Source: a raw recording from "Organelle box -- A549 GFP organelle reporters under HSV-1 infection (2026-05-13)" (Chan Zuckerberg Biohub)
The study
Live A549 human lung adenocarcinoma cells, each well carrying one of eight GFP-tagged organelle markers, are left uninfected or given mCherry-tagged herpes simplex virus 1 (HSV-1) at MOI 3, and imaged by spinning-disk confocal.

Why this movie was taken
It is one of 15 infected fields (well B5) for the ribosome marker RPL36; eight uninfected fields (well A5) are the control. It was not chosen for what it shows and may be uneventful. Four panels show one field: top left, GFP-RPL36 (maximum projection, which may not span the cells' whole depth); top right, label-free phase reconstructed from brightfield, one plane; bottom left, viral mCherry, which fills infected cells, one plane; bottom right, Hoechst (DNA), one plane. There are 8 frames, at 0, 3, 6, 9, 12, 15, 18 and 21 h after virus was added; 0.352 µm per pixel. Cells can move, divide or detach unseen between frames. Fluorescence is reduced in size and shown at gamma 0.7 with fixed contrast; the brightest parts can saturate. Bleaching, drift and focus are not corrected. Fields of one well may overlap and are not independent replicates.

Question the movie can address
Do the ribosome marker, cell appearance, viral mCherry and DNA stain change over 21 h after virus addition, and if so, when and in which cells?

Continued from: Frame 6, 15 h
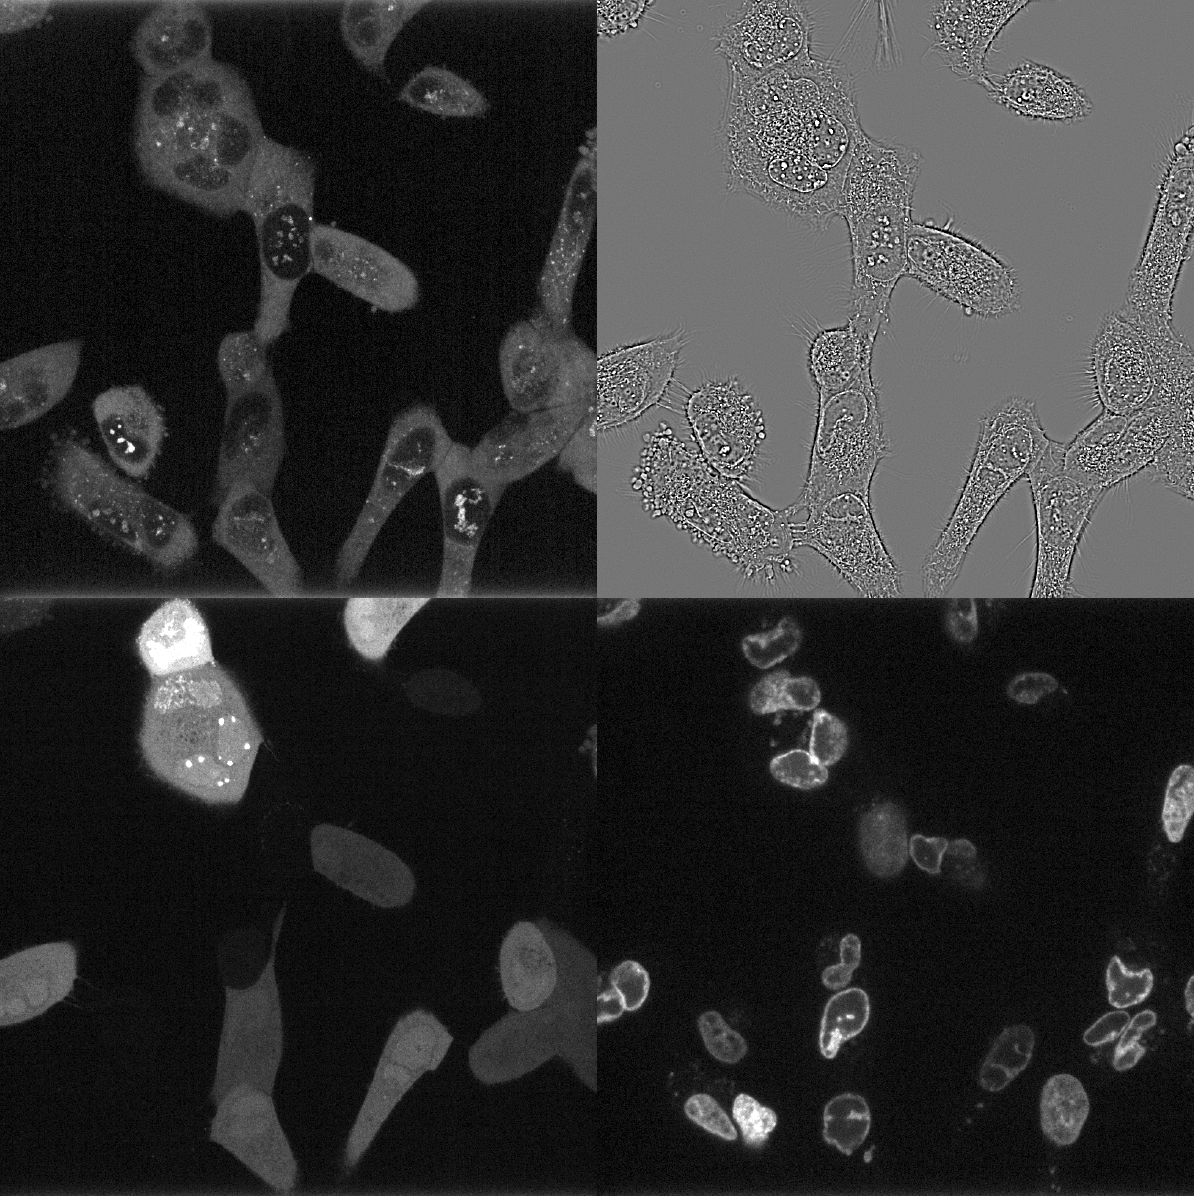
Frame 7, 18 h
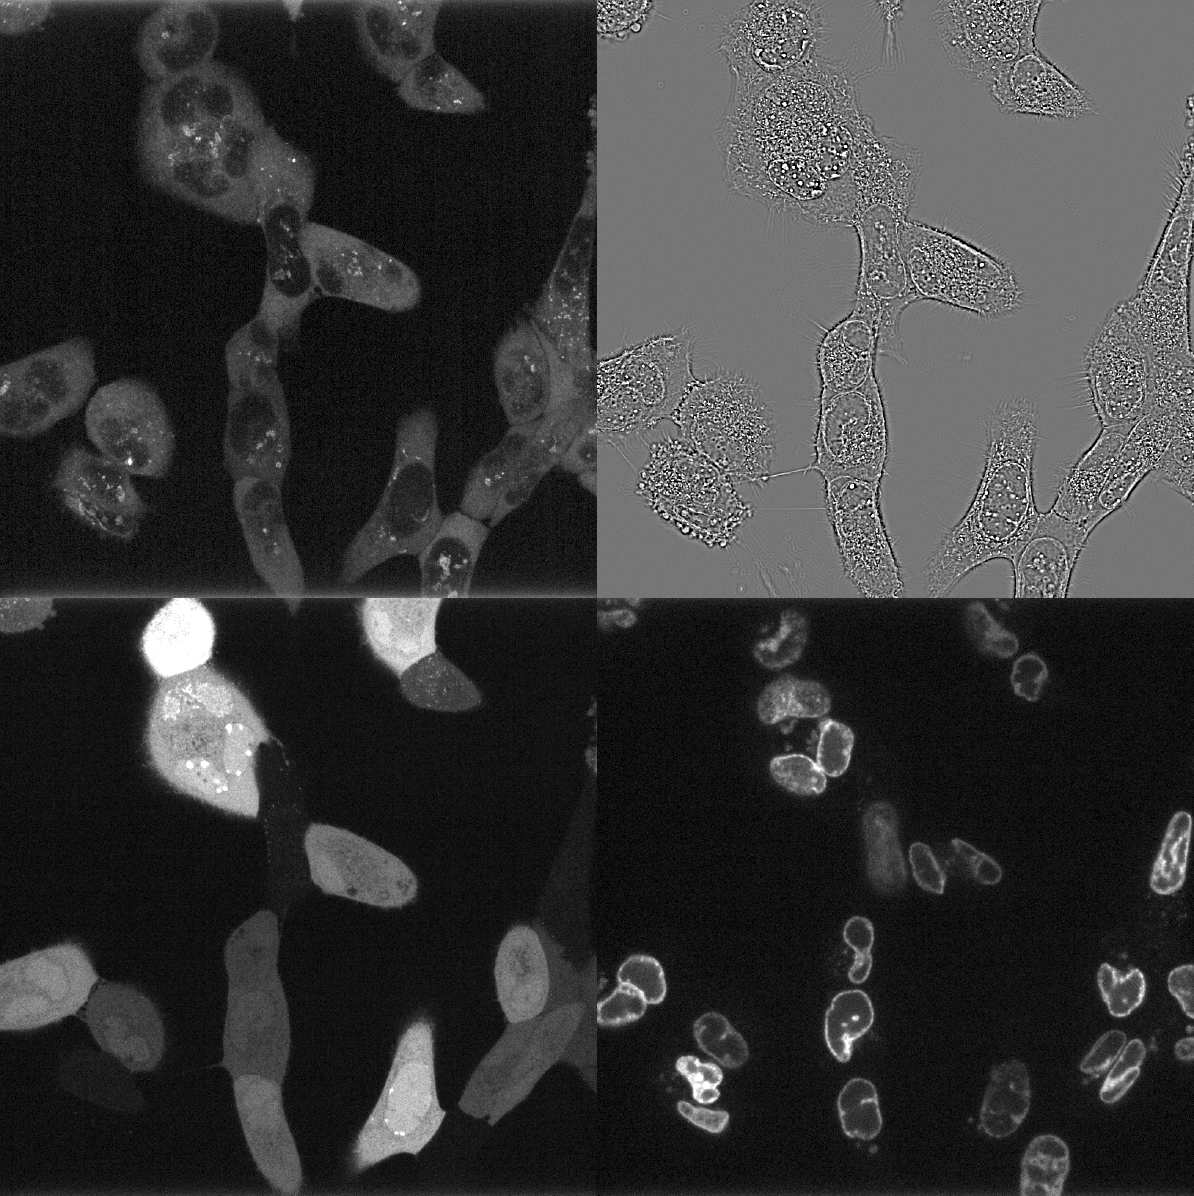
Infection has now reached nearly every cell in view, and the late cells repeat the sequence seen earlier. The contracted lower-left cell, negative with bright nucleoli at 15 h, has turned mCherry-positive and respread. Its chromatin is now a hollow rim, and RPL36 is reduced to small scattered foci. Nucleoli can therefore be lost within one 3 h interval, probably as replication compartments expand and ribosome assembly falters.

The spindle-shaped cell, previously marked only by puncta, now has faint diffuse mCherry and less nucleolar RPL36. This fits virus arriving from neighbours and then expressing genes, though it does not prove that route. In the central column, the small upper cell has climbed to nearly the mCherry level of the cell below, but a cell boundary remains and the lower cell has not been diluted, so it is probably making its own viral protein rather than sharing a fused cytoplasm. The upper-right pair touches but keeps a sharp mCherry step, so contact alone does not mix cytoplasms. Its newly positive lower cell already holds many bright mCherry puncta.

The lower-right cell has only a trace of mCherry and still has bright nucleoli, yet its chromatin is beginning to partition, suggesting reorganisation comes early. At lower left, the beaded cell and the neighbour with compact, lobed chromatin have drawn into one tight cluster. Faint mCherry covers the lobed nucleus, bright and lobed well before this, but stops short of the flattened nucleus beside it, probably the beaded cell's, which keeps spots of nucleolar RPL36.

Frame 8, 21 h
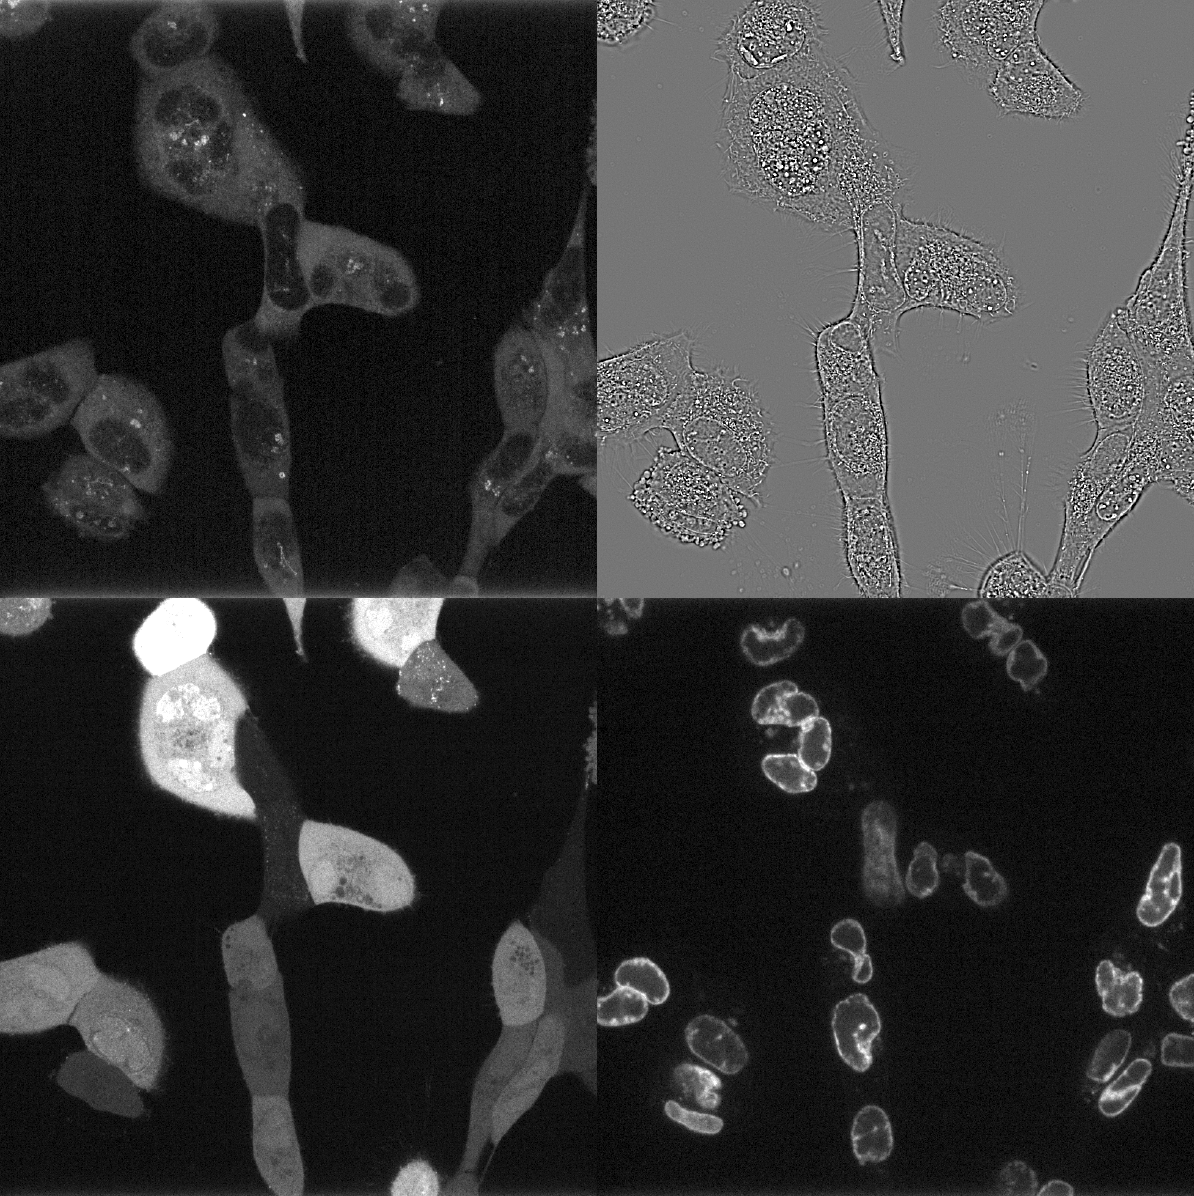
Infection is now in its late phase: the cells keep accumulating viral protein long after losing organised nucleoli. In the trinucleate cell, most nuclear mCherry now forms bright, near-filling domains, consistent with expanding assembly sites if the tag marks capsids; one nucleus has simply lost its discrete foci, and partial saturation hides whether foci merged. Two adjacent chromatin rims at one end suggest that its third nucleus is deeply lobed or really two. The lower cell of the upper-right pair brightens and keeps its puncta, probably virus-protein clusters. The binucleate cell beside the spindle-shaped cell brightens and gathers mCherry-excluding vacuoles between its nuclei.

RPL36 nucleoli do not recover. Most nuclei are dark with thin remnants, and in the multinucleate cells the brightest remaining foci lie in granular cytoplasm between the nuclei, so they are not surviving nucleoli. Diffuse cytoplasmic RPL36 persists, suggesting existing ribosomes outlast the loss of nucleolar structure, although it has fallen further since 0 h than in uninfected fields.

The triangular lower cell has pulled back, leaving retraction fibres that point to a rounded, mCherry-bright cell at the field edge, probably the same one. The lower-right cell with bright nucleoli is no longer identifiable. In the lower-left cluster, the cell with the lobed nucleus has gained mCherry, while the flattened nucleus beside it remains at background and keeps RPL36 spots: a cell still without detectable viral expression, or one infected very late.

In the central column, the upper cell is now brighter than the one below across a clear boundary, so the two remain separate.

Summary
RPL36 is made in the cytoplasm, assembled into large ribosomal subunits in the nucleolus and exported again, so its distribution reports the nucleolar and cytoplasmic ends of ribosome production. From 0 to 6 h the cells kept bright nucleoli and showed no viral mCherry. At 6 h the cells began to contract and the binucleate cell's chromatin had gathered at the nuclear rim. mCherry was clear in three cells at 9 h, in more at 12–15 h and in nearly all in view by 18 h; one lower-left cell stayed at background to 21 h. As cells turned positive, their chromatin became hollow or partitioned and RPL36 thinned to arcs, bars or scattered foci, probably because viral replication compartments displaced both and ribosome assembly faltered. In other work HSV-1 sequesters ribosome-assembly factors and reduces ribosome supply (PMC12204162). By 21 h organised nucleoli were largely gone, while dimmer diffuse cytoplasmic RPL36 persisted, presumably in existing ribosomes. Surface beading was reversible, but contraction was not: cell cover fell from about 46% of the field at 3 h to 24% at 21 h. Later positives could reflect slow first infection or spread.

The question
Yes: all four readouts changed, and two uninfected fields did not change in the same way. Viral mCherry rose from 9 h, cell by cell, and stayed at background in the uninfected fields. Nuclei with a Hoechst rim brighter than the core rose from none at 0 h to about 60% at 15 h, against at most 12% in uninfected fields. Nucleolar RPL36 declined mainly from 9–12 h in cells with mCherry or reorganised chromatin, by about 67% by 21 h, against about 40% in uninfected fields. Cytoplasmic RPL36 near nuclei fell about 47%, against 27–33%. Much of the absolute dimming is therefore not specific to infection and may include bleaching, but the loss of nucleolar pattern is. Cells contracted from 6 h while uninfected cells spread and filled their fields. Beading matched infection poorly, being present at 0 h. Two other infected fields of this well showed similar trends, but they are not independent replicates. Focus, projection and 3 h sampling limit exact timing.

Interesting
1. Chromatin reorganised before mCherry was clear: in the binucleate cell at 6 versus 9 h, and in left-edge, central and right-hand cells at 9 versus 12 h. In the binucleate cell nucleoli were still bright. Hoechst pattern may therefore flag infection early. Fairly sure of the order against this reporter, whose detection lags. Test: track single cells every 15 minutes with a replication-compartment marker such as ICP8, alongside uninfected cells.

2. Nuclei sharing the trinucleate cytoplasm differed at 12–15 h: one, lobed or possibly two, held fine, clustered mCherry, the others a few large foci. Each nucleus may run its own viral programme, perhaps because it received genomes at a different time. The difference is clear; the cause is a guess. Test: label viral genomes and a capsid protein, and image in three dimensions.

3. The pair beside the spindle-shaped cell had a sharp mCherry boundary at 12 h and equal mCherry by 15 h, while other touching cells kept steps to 21 h. Incompletely divided sisters with an open bridge should not have shown that boundary, so fusion is likely, and may be selective. Equal brightness alone is not enough: the central column's cells nearly matched at 18 h but stayed separate. Test: mix differently labelled cells, with and without viral glycoprotein B.

